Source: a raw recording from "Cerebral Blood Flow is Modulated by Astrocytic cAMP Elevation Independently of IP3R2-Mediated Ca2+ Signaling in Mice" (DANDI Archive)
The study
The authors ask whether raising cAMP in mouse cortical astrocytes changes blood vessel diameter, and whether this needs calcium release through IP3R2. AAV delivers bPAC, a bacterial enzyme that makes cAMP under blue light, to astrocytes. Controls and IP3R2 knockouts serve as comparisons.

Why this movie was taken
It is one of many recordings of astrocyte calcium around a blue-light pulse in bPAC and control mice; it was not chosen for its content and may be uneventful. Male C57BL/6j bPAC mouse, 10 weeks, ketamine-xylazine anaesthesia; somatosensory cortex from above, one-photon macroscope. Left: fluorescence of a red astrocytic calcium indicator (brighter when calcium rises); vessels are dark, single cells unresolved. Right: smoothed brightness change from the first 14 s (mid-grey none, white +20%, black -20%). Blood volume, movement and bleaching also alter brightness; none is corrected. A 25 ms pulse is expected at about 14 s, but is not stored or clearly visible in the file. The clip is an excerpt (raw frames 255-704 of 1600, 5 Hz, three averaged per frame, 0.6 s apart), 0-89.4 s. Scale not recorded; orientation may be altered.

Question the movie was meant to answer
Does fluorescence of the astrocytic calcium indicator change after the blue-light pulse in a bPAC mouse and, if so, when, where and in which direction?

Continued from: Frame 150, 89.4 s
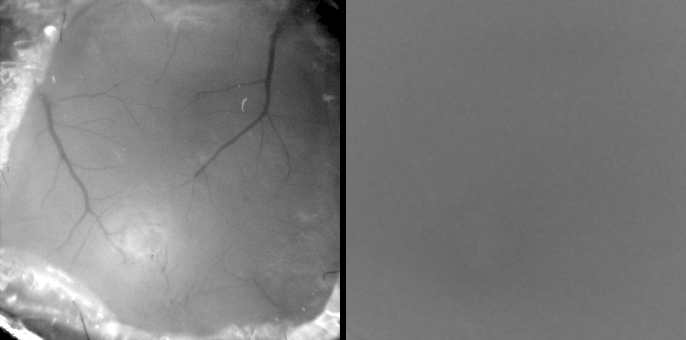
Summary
Astrocytes tile the cortex and wrap its vessels, so their calcium signals can link neural activity to blood flow. Here blue light should switch on bPAC and raise cAMP inside them without engaging a receptor; cAMP itself is not measured. From 0 to about 16 s the astrocytes stayed at resting calcium. From 16.8 s, about 3 s after the expected pulse, calcium rose around the strongly expressing patch. Indicator signal there climbed fastest at 19-20 s (about 3% per second), reached about 10% above baseline at 20.4 s and roughly 13% at 23-24 s, probably as release or entry outran clearance. The patch's core rose in step but only to about 9%. The signal then fell more slowly and almost linearly, at about 2% per second, to about 6% at 28.2 s and near baseline by 32.4 s. It went on to about 2.4% below baseline at 39.0 s and about 3% from 45 s, ending at 3.4%, with no second transient. That offset mixes a slow shared drift, probably bleaching, with a local component that eased from about 1.4% to 0.9%. The surface vessels kept their visible calibre, within about 3%.

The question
Yes: astrocytic indicator fluorescence increased once after the expected pulse. The rise was detectable at 16.8 s, clear by 18.0 s, still growing at 20.4 s, maximal at 23-24 s, falling at 28.2 s and over by about 32-33 s. It was strongest in a broad area around the strongly expressing patch, weaker in its core and fainter across distant cortex, where scattered light may contribute. The small later decrease (39.0-89.4 s) is not secure evidence of lowered calcium. Two control recordings showed only slow dimming with no rise, while three other bPAC recordings, one from this mouse, showed a larger transient beginning at about 16-17 s. That supports a bPAC effect, but pulse time is assumed, blood volume is uncorrected, and no IP3R2 knockout was compared.

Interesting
1. The flank facing the other vessel tree led the opposite flank by about 0.6 s on the rise, and the opposite flank recovered last. This could reflect local differences in bPAC level or light dose, or a slow spread between astrocytes. In the three other bPAC recordings the earliest area also lay near the middle of the field and the same side lagged, which hints at a fixed pattern of light. The order is fairly sure, the cause is not. Two-photon imaging with uniform illumination, a bPAC expression map and gap-junction block would help.

2. The core brightened about a third less than its ring, at much the same time. It may be an injection site with reactive or damaged cells, or bright background diluting the fractional change; dilution is probably only part of it, since the core's absolute gain was also smaller, by about a fifth. The difference is sure; the explanation is a guess. Histology for GFAP and viral expression, or ATP as a second stimulus, would test it.

3. A faint inverted ring outlasted the transient, around a core that stayed nearer baseline, and eased by about a third over 45-85 s. It could mean reduced calcium while stores refill, or extra blood in unresolved small vessels. All three other bPAC recordings also sank below baseline soon after their transient, whereas controls only drifted down. I am fairly sure of the local dip, with low confidence in its cause. Simultaneous haemoglobin reflectance imaging and a calcium-insensitive fluorophore would separate these.

